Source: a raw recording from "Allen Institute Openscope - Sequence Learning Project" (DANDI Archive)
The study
Head-fixed mice passively watched three 2 s greyscale natural movie clips (A, B, C) while two-photon imaging covered four visual cortical areas at two depths each. Random-order sessions came before and after training on the fixed sequence A-B-C. The project asks whether cortical neurons come to predict a learned sequence, and whether this is common to several areas.

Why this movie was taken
It is one of many recordings, a 59.32 s excerpt 20 min into a random-order session with 5 earlier training sessions on record; it was not chosen for its content. Awake female mouse 703102 (149 days, Cux2-CreERT2;Camk2a-tTA;Ai93), V1, 153 µm deep; running speed 0 throughout. GCaMP6f in upper-layer excitatory neurons brightens when a cell fires. Left: fluorescence, fixed contrast. Right: dF/F against each pixel's clip median, 0% black to +41% white; flickering speckle is noise. Four raw frames averaged per frame (142 frames, about 0.42 s each), motion-corrected, smoothed; 1.21 µm pixels. Onsets (s), back to back: A 0.8, 6.8, 12.8, 44.9, 46.9, 50.9, 54.9, 58.9; B -1.2, 2.8, 4.8, 16.8, 18.8, 30.8, 32.8, 36.9; C 8.8, 14.8, 20.8, 24.8, 26.8, 28.8, 38.9, 40.9, 48.9, 56.9; grey 10.8, 22.8, 34.9, 42.9, 52.9.

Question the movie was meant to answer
Which cells, if any, change in fluorescence, when, and is there any relation to the clips or grey screen?

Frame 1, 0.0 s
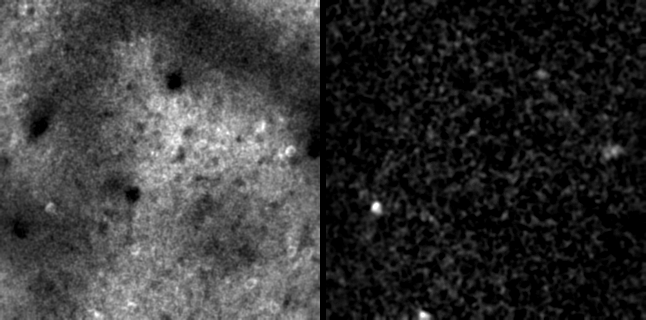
These are layer 2/3 excitatory neurons of mouse primary visual cortex, whose cytoplasmic GCaMP6f brightens when spikes let calcium in. Many somata appear as rings because the sensor is largely kept out of the nucleus, and the haze between them is neuropil, the mixed dendrites and axons of many cells. The round dark holes are probably blood vessels passing through the plane, and the broad dim band is probably the shadow of a surface vessel, so low signal there does not mean silent tissue. In V1 generally, thalamic and recurrent input drives each cell by its preferred local features, and upper-layer firing is sparse. The experiment asks whether training on A-B-C has added predictive signals; here the clips come in random order, so responses can be compared across different preceding clips.

The mouse is stationary and about 1.2 s into clip B. Most of the population sits near baseline, while two small cell-sized sources are strongly elevated: a ring-shaped soma between two vessels and a source cut by the field's edge. A bright ring near the opposite side and one other spot are weakly raised. Since calcium signals outlast spikes, these cells may have fired slightly earlier, and one frame cannot tie them to B.

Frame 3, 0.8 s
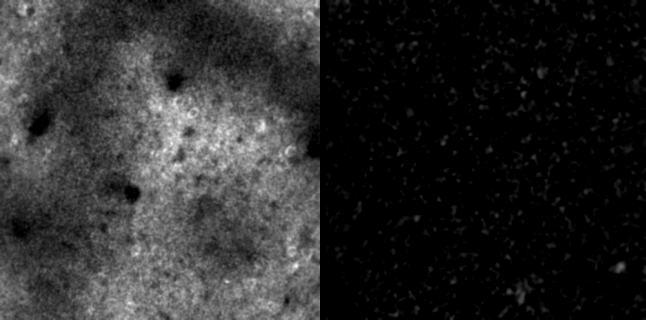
A few layer 2/3 neurons take turns firing briefly late in clip B, instead of the same cells staying active. The two cells that were strongest at the start lose their signal within about 0.4 s. As they fade, a soma at the margin of the shaded band, a cell near the lateral edge and an elongated source, perhaps a soma with a dendrite, brighten. The first is back at baseline by 0.8 s, and only faint signal remains in the other two. GCaMP6f typically decays within a few hundred milliseconds after a few spikes, so these were probably short bursts, fitting brief passages of the clip driving different cells, though spontaneous firing would look the same.

The background also falls below its clip median across the field as B gives way to A. Reduced neuropil activity could cause this, but so could a small axial shift of the tissue. It is too early to read it as a response to A.

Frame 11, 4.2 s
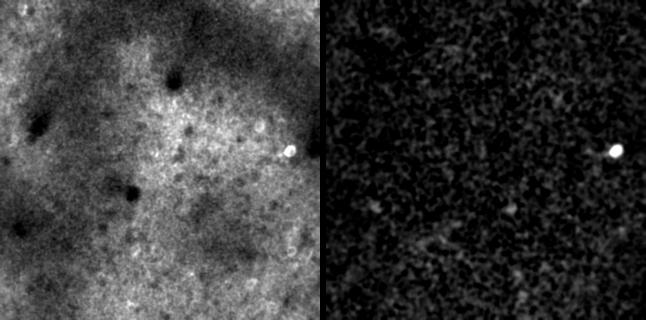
Layer 2/3 neurons fire in small, changing groups, with different cells active in A and in the second B. About 0.5 s into A, a source at the field's edge, a ring-shaped soma and a few weaker cells brighten together, consistent with a shared visual drive. They fade within about 0.4 s as another soma, in the upper part of the field, brightens strongly 0.9 s into A. Little is active through the rest of A, and one soma brightens modestly around B onset.

About 1 s into B, a soma among the vessels becomes strongly elevated, with a weaker lower-edge source. It is nearly gone 0.4 s later, when a ring-shaped cell beside the lateral vessel rises from near baseline to beyond the display limit, probably through a burst of several spikes. A faint streak from it may be a proximal dendrite.

These are probably cells already raised 1.2 s into the previous B, suggesting B-locked firing, but two showings are weak evidence. The background also recovers toward its median and slightly above it, so the earlier dip was transient; neuropil activity or axial drift could explain both.

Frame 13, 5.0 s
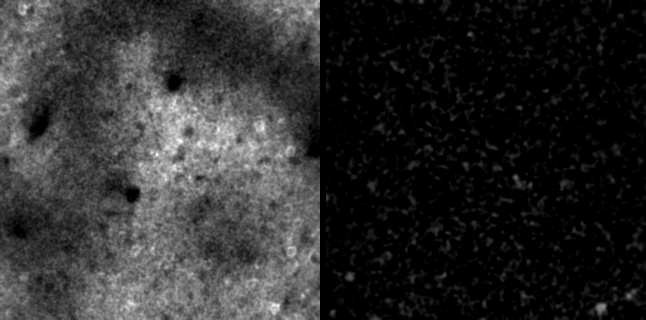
The strongly driven cell beside the lateral vessel stops firing before clip B ends. Its GCaMP6f signal falls from beyond the display limit to a faint remnant within about 0.4 s and is gone by 5.0 s, so it probably fired one short burst with no sustained activity after it. Firing passes weakly to other layer 2/3 cells: a central soma and a small source in the opposite lower part of the field rise 1.8 s into B and are fading by 5.0 s, when a ring-shaped soma near the lower edge brightens modestly. B has just restarted, so that soma may be responding to its opening or still reflecting the end of the last showing. The soma at the shaded band's margin, strong late in the opening B, stays silent late in this one, so any preference it has for that passage is not reliable.

The background again falls below its median across the field, now as B follows B. The earlier dip therefore need not involve A; reduced drive late in B could explain both, but so could axial movement. This repeat will test whether the bursts about 1 s into B recur.

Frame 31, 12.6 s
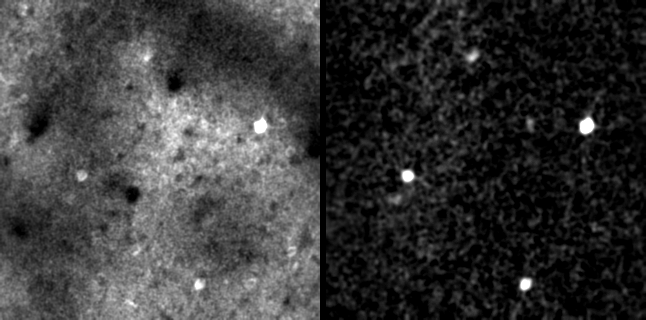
Layer 2/3 firing does not depend on the movies: the strongest group so far builds late in the grey screen. Three separated somata, including one visible at rest as a bright ring, start to brighten together 1.4 s into grey and reach or pass the display limit at 1.8 s, when a fourth source joins. The same cells were silent at 0.6 and 1.0 s into grey, so this is not a simple response to the end of C. Spontaneous recurrent input or a change in arousal, which can occur without running, probably drives it. Anticipation of the next clip is possible, but one grey period cannot show it.

Before this, the clips recruited small, different groups. Two somata burst 1.5 s into B. Sources at both lateral edges flash 0.4 s into A, one of them probably the edge source active early in the previous A. A corner source flashes 0.5 s into C, and a soma beside a vessel stays beyond the display limit 1.3-1.7 s into C with a lower-edge source. A compact source beside the lateral vessel flashes as C gives way to grey. The soma between the vessels, active about 1 s into both previous Bs, is silent in this one, and the ring-shaped soma near the lateral vessel is only weakly raised, so those B responses are not reliable.

The background falls in A and in early grey and rises late in grey, so its swings do not belong to one clip; neuropil activity and axial movement both remain possible.

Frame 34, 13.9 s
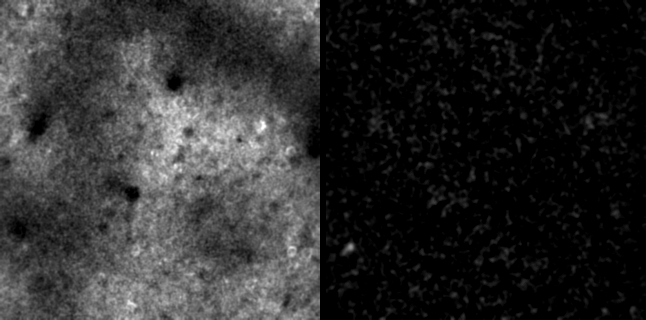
The group that fired together late in the grey screen shuts down as clip A begins. Its three somata are still strongly elevated 0.2 s into A, with two already weakening. By 0.7 s they have fallen to faint remnants, and by 1.1 s they are close to baseline. Their high signal at A onset therefore began before the clip and is probably residual calcium, perhaps with a few last spikes, rather than a response to A. The shared timing fits a brief network event in grey, with each cell's sensor then decaying.

As they fade, a different set takes over: a source at the field's lateral edge is strong at 0.2 and 0.7 s into A, while a few weaker cells rise and fall. The same place brightened 0.4-0.5 s into both earlier As, so three showings out of three now make it a good candidate for a response to A's opening. A source at the opposite edge, which flashed early in the previous A, also rises more weakly at 0.2 s.

By 1.1 s into A only one small source is weakly raised, and the background dips again, as it did during earlier A showings; reduced neuropil activity or axial drift remain possible.

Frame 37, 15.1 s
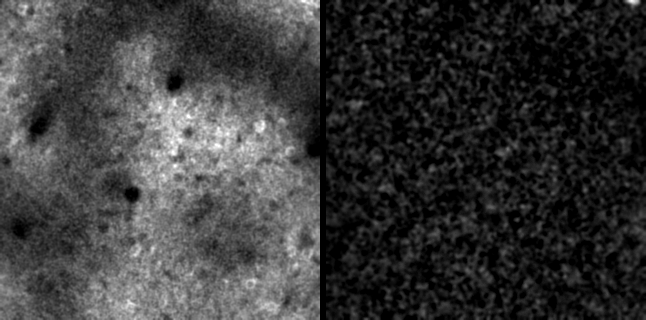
Layer 2/3 neurons continue to hand brief firing from one cell to another through the second half of A. The small source raised at 1.1 s fades within about 0.4 s while a different cell nearby brightens modestly. That cell is also back near baseline by 1.9 s, when a ring-shaped soma near the lower edge rises, and it too has faded by 0.3 s into C. Each probably fired only a few spikes.

Just after C begins, a source cut by the corner of the field goes from no visible signal to strongly elevated. It was also strong 0.5 s into the previous C, so its timing fits a fast visual response to C's opening, although two showings are weak evidence.

The background starts to recover before C begins, so C alone did not trigger it, and it rises further early in C. The bright-ringed soma near the lateral edge becomes less distinct because calcium left from its burst in grey is clearing. Elsewhere the somatic rings stay as clear as before, which favours neuropil activity over axial drift.

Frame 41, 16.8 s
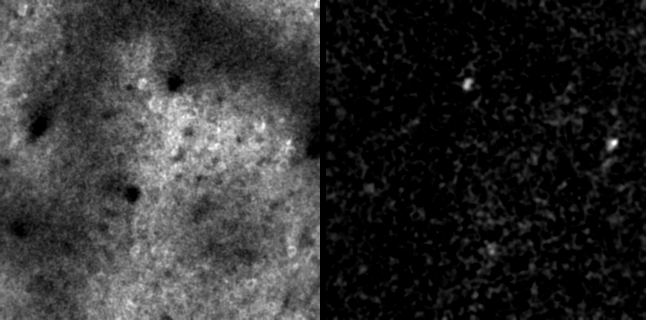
Late in C, layer 2/3 activity becomes briefly coordinated. The corner source that brightened at C onset stays elevated to about 0.8 s and weakens by 1.2 s, so it probably fired for longer than most cells here. At about 1.6 s, two widely separated somata, one beside a vessel and one near the lateral margin, jump beyond the display limit together with an edge source. The vessel-side soma and the edge source also fired 1.3-1.7 s into the previous C, so shared drive from that passage is more likely than a chance network event; the lateral soma stayed quiet then.

By B onset only the soma beside the vessel remains partly elevated, while a compact source beside the lateral vessel rises. It is a close neighbour of the ring-shaped soma that burst in an earlier B, not the same source, and it also flashed as the previous C ended, so it may follow the end of C.

The background falls again by a similar fraction across the field, without the somatic rings gaining contrast, so reduced neuropil activity explains it better than axial movement.

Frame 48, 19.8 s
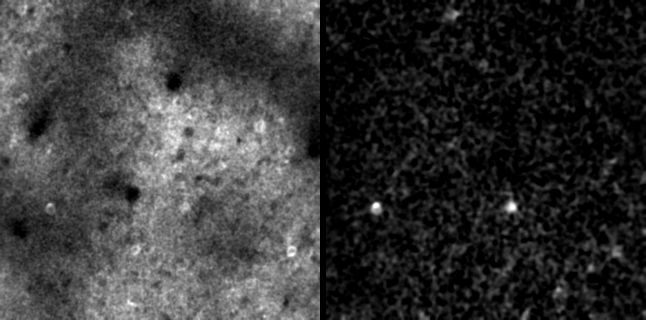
Clip B now appears to recruit the same layer 2/3 neurons at a repeatable moment. The ring-shaped soma between two vessels bursts beyond the display limit 0.9 s into this B, is almost back to baseline by 1.7 s, and fires strongly again 1.0 s into the next B. A more central cell rises with it both times, faintly then strongly. The ring-shaped soma is probably the one raised about 1 s into the first two showings of B, which makes chance less likely, although it missed the third. These two Bs follow C and B respectively, so the firing is better explained by a feature in that passage than by a prediction from the preceding clip.

At 1.7 s into the first of these Bs, a soma at the shaded band's margin also bursts, with a weaker central soma, and is nearly silent by the next onset. A similarly placed cell rose late in the opening B, so it may prefer a later passage; the next late B can test this.

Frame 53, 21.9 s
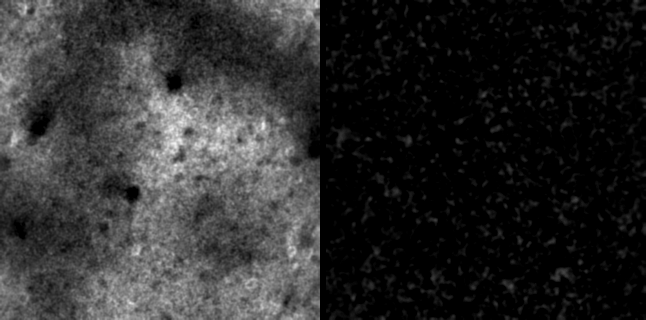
Clip B's late passage again appears to drive the soma at the shaded band's margin. This layer 2/3 neuron jumps beyond the display limit 1.4 s into B, is still strongly elevated at 1.8 s and has nearly gone by 0.2 s into C. It is the cell that burst at a similar point in the previous B, and probably the one raised late in the opening B, so a preference for that passage looks more likely. The cells active about 1 s into B have mostly faded by then, consistent with successive passages recruiting different neurons. An elongated source and a cell near the lower edge also rise at 1.8 s.

Just after C begins, a bright-ringed soma near the lateral edge bursts, then almost returns to baseline by 0.7 s. It could be responding to C's opening or the end of B. The source at the field's corner brightens at 0.7 s, as it did early in both previous Cs, so a response to C's opening is now likely. By 1.1 s almost no cells are raised and the background falls across the field. The somatic rings keep their contrast, so reduced neuropil activity is the likelier cause.

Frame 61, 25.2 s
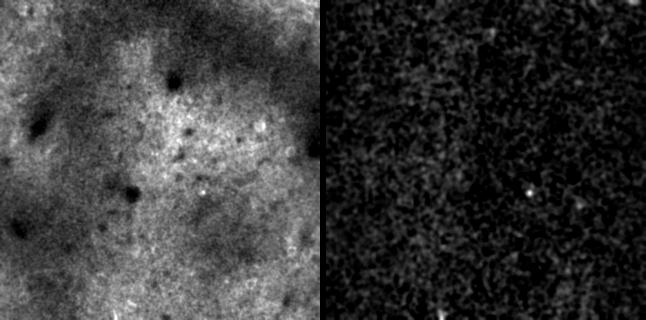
The layer 2/3 population stays almost silent from late C through at least the first 1.2 s of grey, with only one bright-ringed soma weakly raised during grey. The soma beside a vessel, which fired late in both previous Cs, and the lateral soma that joined it once show nothing from 1.1 to 1.9 s into this C. That is a real failure rather than a burst missed between samples, and it comes in the first C to follow B.

The strong group seen late in the first grey is also missing, so that event was probably spontaneous rather than a regular response to grey or anticipation of the next clip.

Instead, one compact source is strongly elevated right at C onset and only slightly weaker 0.4 s later. It may have started in grey. Its small size suggests the edge of a soma, or a dendrite. By 0.4 s a lower-edge source and the corner source have joined it. The corner source has been active early in every C so far, which makes a response to C's opening likely.

The background stays low through grey and recovers only as C begins, so C may drive this rise, probably through neuropil activity.

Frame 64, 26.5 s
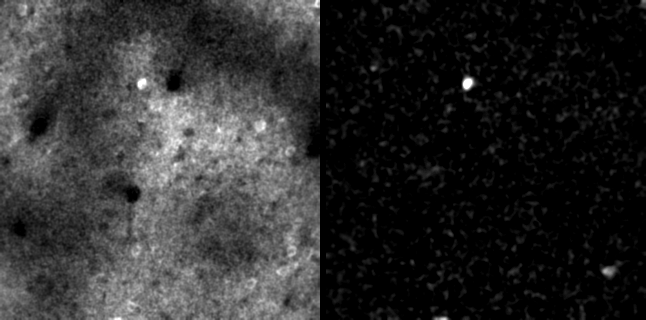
Late in clip C, one layer 2/3 neuron fires strongly in an otherwise quiet population. The soma beside a vessel shows no clear signal 0.9 s into C, is beyond the display limit by 1.3 s and remains so at 1.7 s, probably through a burst of several spikes. A faint curved process, probably a proximal dendrite, appears with it but almost disappears 0.4 s later. Calcium may clear faster from a thin dendrite, but a small axial shift could also hide it.

A lower lateral soma rises more modestly at the same time, as a lower-edge source reappears. The vessel-side soma and lower-edge source also fired late in the first two Cs, and the lower lateral soma in one of them, so a preference for this passage regains support. Their absence from the intervening C suggests that the response can fail. The C starting at 26.8 s can test this.

The compact source bright early in C has gone by 0.9 s, and a weak neighbour fades soon after. The background dips again by 1.7 s, without silencing the bursting soma.

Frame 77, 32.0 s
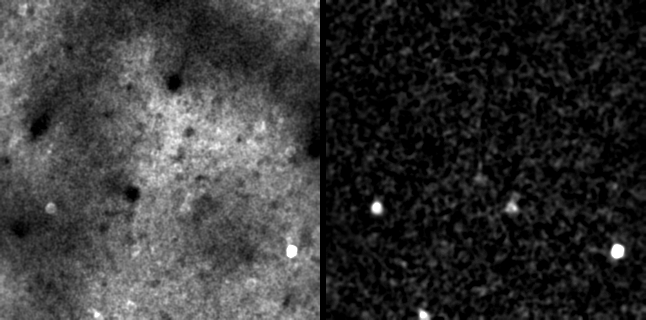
Clip C now drives a repeatable succession of layer 2/3 neurons. The soma beside a vessel is beyond the display limit from 1.4 s into one C and 1.5 s into the next, but shows no clear signal about 0.5 s into either. It has fired in three consecutive showings and five of six so far, too regular to be easily spontaneous. A lower lateral soma and, more weakly at first, a lower-edge source join it, while the corner source is strong only at the early samples. Different passages therefore probably engage different cells.

These Cs follow grey or C, and the two earliest responses followed A, so no one preceding clip is required. The missing response came when C followed B, its trained predecessor; reduced firing to an expected clip is possible, but that is one trial, and the C at 38.9 s can test it.

The compact source beside the lateral vessel flashes as the first of these C-to-C changes occurs, as at two earlier C endings, but not at the next two.

By 0.3 s into B the C cells are nearly silent. From 0.8 to 1.2 s another set fires, including the ring-shaped soma between vessels, supporting its B preference. A lateral soma, also active late in one C, is strongest, so it is not B-specific.

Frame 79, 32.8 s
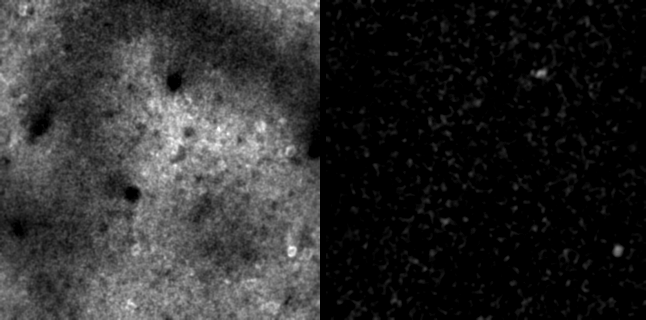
Clip B's late passage drives the layer 2/3 soma at the shaded band's margin again, with the handover to it completed within about 0.4 s. The cell shows no signal 1.2 s into B, is beyond the display limit at 1.6 s, and keeps only a weak, irregular remnant as the next B begins. It burst at a similar point in both B showings around 18-20 s, so a visual preference for this passage is now more convincing than spontaneous firing. Those showings followed C, B and now C again, so it does not need one particular preceding clip.

The ring-shaped soma between vessels, the more central cell and the lower-edge source are near baseline by 1.6 s, again placing them in an earlier passage. A weak source near a vessel rises with the margin soma. The lateral soma fades more slowly, probably because it fired more spikes.

The background falls by about 2% as this B ends, with no gain in the contrast of the somatic rings. Reduced neuropil activity late in B is the likelier cause, as at earlier B endings. This B repeat offers another test.

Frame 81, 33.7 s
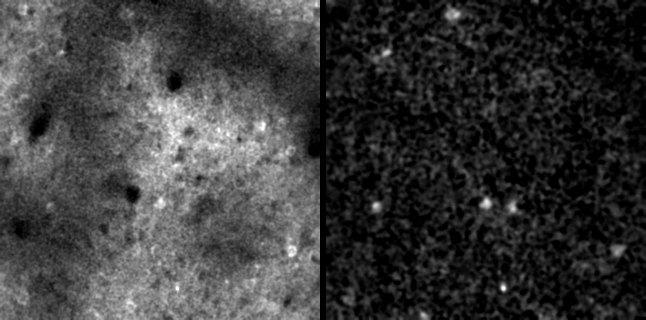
Clip B again recruits successive small sets of layer 2/3 neurons, with the widest group about 0.9 s in. At 0.4 s, a ring-shaped soma among the vessels rises from baseline, and the lateral soma rebrightens from its decaying remnant, so it must have fired again. Firing both before and after this B onset fits neither B's opening nor one fixed passage. By 0.9 s the first soma has faded and the lateral one is weak, while two central cells, a soma between the lateral vessels and several smaller sources rise together.

This is when the earlier B pair burst, and the soma between the lateral vessels and one of the central cells lie in the same places as that pair, which supports a feature preference after another B-B transition. The response is weaker than in the previous B, so its size varies.

The background also rises here, as it did about 1 s into earlier Bs, by a similar fraction across the field. Shared visual drive to the neuropil probably explains this. The margin soma is almost silent, as expected before B's late passage.

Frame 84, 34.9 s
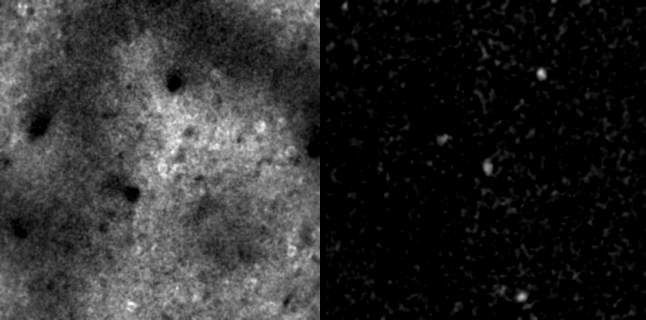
Clip B's late passage recruits the layer 2/3 soma at the shaded band's margin for the fifth time. It starts to brighten 1.3 s into B, exceeds the display limit at 1.7 s and is already fading as grey begins. It was silent in only one B and weak in another, both before 7 s. This B follows B, and earlier responses came after both C and B, so a visual feature explains the timing better than prediction from the preceding clip.

The other cells again hand over quickly. One central cell active at 0.9 s is nearly gone by 1.3 s, while its neighbour becomes a brighter, elongated source, perhaps two touching cells, then fades. A lower-edge source flashes at 1.3 s, and a separate lower soma bursts at 1.7 s, as one did late in several earlier Bs, so it may share this preference. A central soma also rises at 1.7 s, as it did late in three earlier Bs.

The remaining signals at grey onset began during B, and are probably residual calcium rather than responses to grey. The background falls across the field as B ends, which probably reflects reduced neuropil activity, since the somatic rings do not sharpen.

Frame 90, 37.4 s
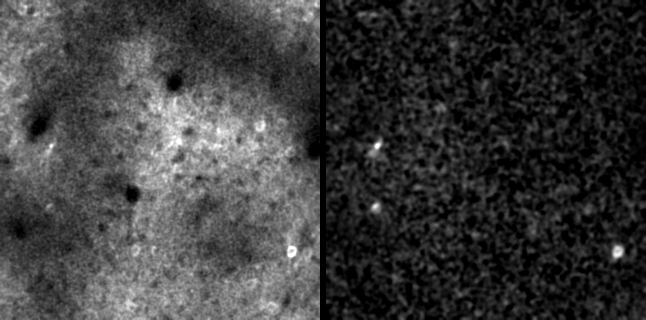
The layer 2/3 population falls nearly silent in grey, then restarts with different cells around B onset. The late-B signals, including the margin soma's, are gone within about 0.4 s, confirming residual calcium rather than a grey response. The background falls with them to about 4% below its median, its lowest so far, as expected if neuropil loses its visual drive when the clip ends. No cell-sized source stands out from 0.4 to 1.7 s into grey, so the strong group seen late in the first grey is missing again, as in the second. This weakens anticipation as its cause.

A compact soma in the dim lower region jumps beyond the display limit in the frame centred about 0.1 s into B, then vanishes by 0.5 s. That is very early for a visual response, so it may have fired at the end of grey. By 0.5 s, two sources near the lateral vessels and a ring-shaped lower lateral soma burst. If the latter is the lateral soma that rebrightened at 0.4 s into the previous B, it may also prefer an early B passage.

The background returns to its median during grey, before B, then climbs to about 4% above it by 0.5 s into B, so B probably drives the second part of the rise.

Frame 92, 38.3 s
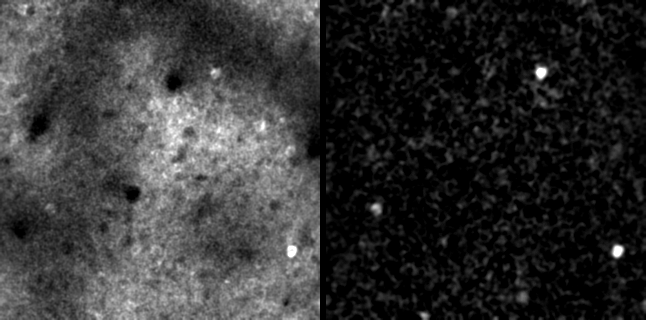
Clip B now recruits the layer 2/3 soma at the shaded band's margin directly after a grey screen. The cell shows no clear signal 1.0 s into B and exceeds the display limit at 1.4 s, matching its late-passage timing in the five earlier strong showings. It has now fired after C, B and grey, so a visual feature in B explains it better than prediction from a particular preceding clip.

At 1.0 s another group peaks: a soma between the lateral vessels, probably the one that burst at this point in earlier Bs, with a source near the upper edge, a lower-edge source and two weak central cells. Most have faded by 1.4 s. The lower lateral soma remains beyond the limit at both times, so it probably kept firing longer. Thin streaks beside it and the upper-edge source at 1.0 s are probably dendrites carrying calcium.

The background peaks about 4% above its median at 1.0 s and falls toward it by 1.4 s. The margin soma brightens as this happens, so a brightness change shared by the whole field cannot explain its rise.

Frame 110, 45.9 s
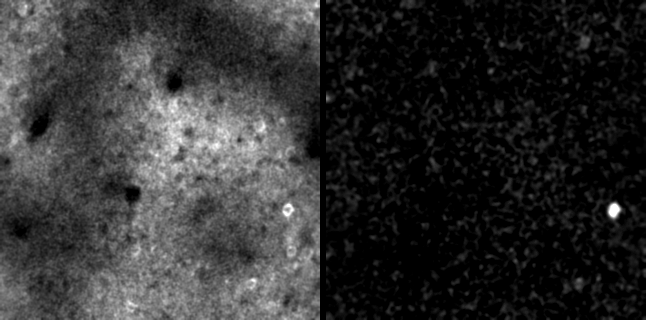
Clip C recruits its layer 2/3 neurons fully even after B, its trained predecessor. In the C that follows B, the corner source is bright at 0.6 s, and the soma beside a vessel is beyond the display limit at 1.5 s with the lower lateral soma and lower-edge source, then decays by 1.9 s. The vessel-side soma fires again 1.2-1.6 s into the next C, this time almost alone. Its burst after B is as large as in earlier Cs, so the one failure after B looks like trial-to-trial variability rather than consistent suppression of an expected clip, although saturation could hide a small reduction. The ring-shaped lower lateral soma of the last B fires again 0.2 s into the first C, as it did in the previous C that followed B.

The vessel-side soma is silent 0.4 s into grey. A lower-edge soma then rises and bursts beyond the display limit at 0.9 s, and has faded by 1.7 s, so one cell can fire in mid-grey, but the strong late-grey group is missing again.

A's opening again engages both lateral-edge sources: one is beyond the limit 0.1-0.5 s in and the other is weaker, as in the two previous As. A ring-shaped lateral soma then bursts 1.0 s into A, probably with several spikes, but one showing cannot link it to A.

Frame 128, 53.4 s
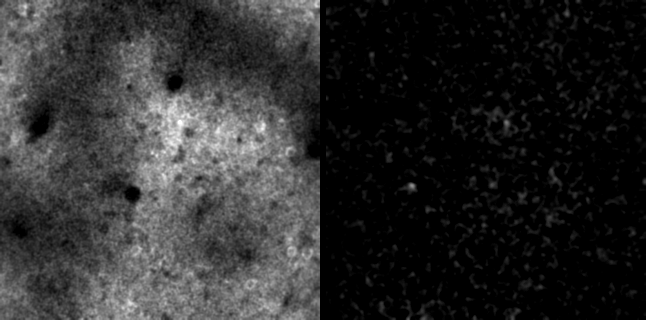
The ring-shaped lateral soma seems not to be driven by a fixed passage of clip A. Its signal fades to a remnant late in the first A, then is strong again 0.2 s into the next, so it burst a second time. Yet it shows nothing later in that A or 1.3 s into a third, and it is weakly raised as C ends. Spontaneous firing fits better.

A's opening is more regular at the lateral edges. The source on one edge rises early in both As, though weakly in the first, and has now done so in all six showings. The opposite-edge source skips the first but passes the display limit 0.4 s into the second.

A lower soma bursts as A gives way to C. C then engages the corner source at 0.3-0.7 s and the vessel-side soma at 1.6 s, after A. As C ends, the compact source beside the lateral vessel is strong, with weaker lower lateral and edge sources. It has flashed at three earlier C endings, so late C may drive it in some showings. A different lower soma fires 1.3 s into A.

By 0.5 s into grey the population is nearly silent, with one small source weakly raised, and the background dips again, without any clear grey response.

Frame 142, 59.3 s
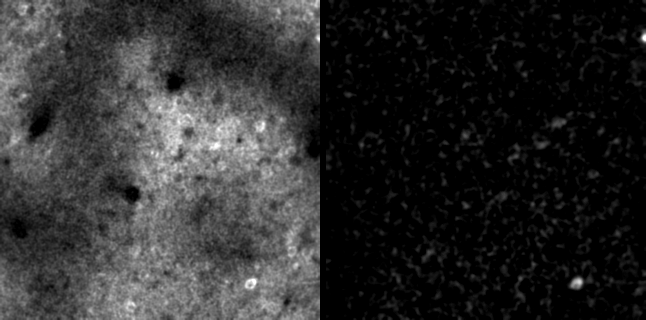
Clip C recruits its layer 2/3 neurons once more, now after A. The corner source is faint 0.3 s into C and strong at 0.7 s. The soma beside a vessel is beyond the display limit from 1.2 to 1.6 s, joined by a second vessel-side soma, a lower-edge source and a weaker lower lateral one. All are near baseline 0.4 s into A. The vessel-side cell has now burst late in C after grey, C, B and A, so a visual feature explains it better than a learned prediction, although it failed once in ten showings.

A's opening also has a repeatable response. The source at one lateral edge is strong 0.2 s into the first A and 0.4 s into the next, so it has brightened early in all eight showings of A and in no other clip. The opposite-edge source is strong early in the first A but silent 0.4 s into the next. Other A firing varies: a lateral soma bursts 0.6 s into the first A only. A ring-shaped lower soma is active 1.5 s into A, early in C and early in the next A, so no fixed passage explains it.

One cell near the field's upper corner rises modestly 1.4-1.8 s into grey, but no strong somatic burst is visible, which again offers no support for anticipatory firing.

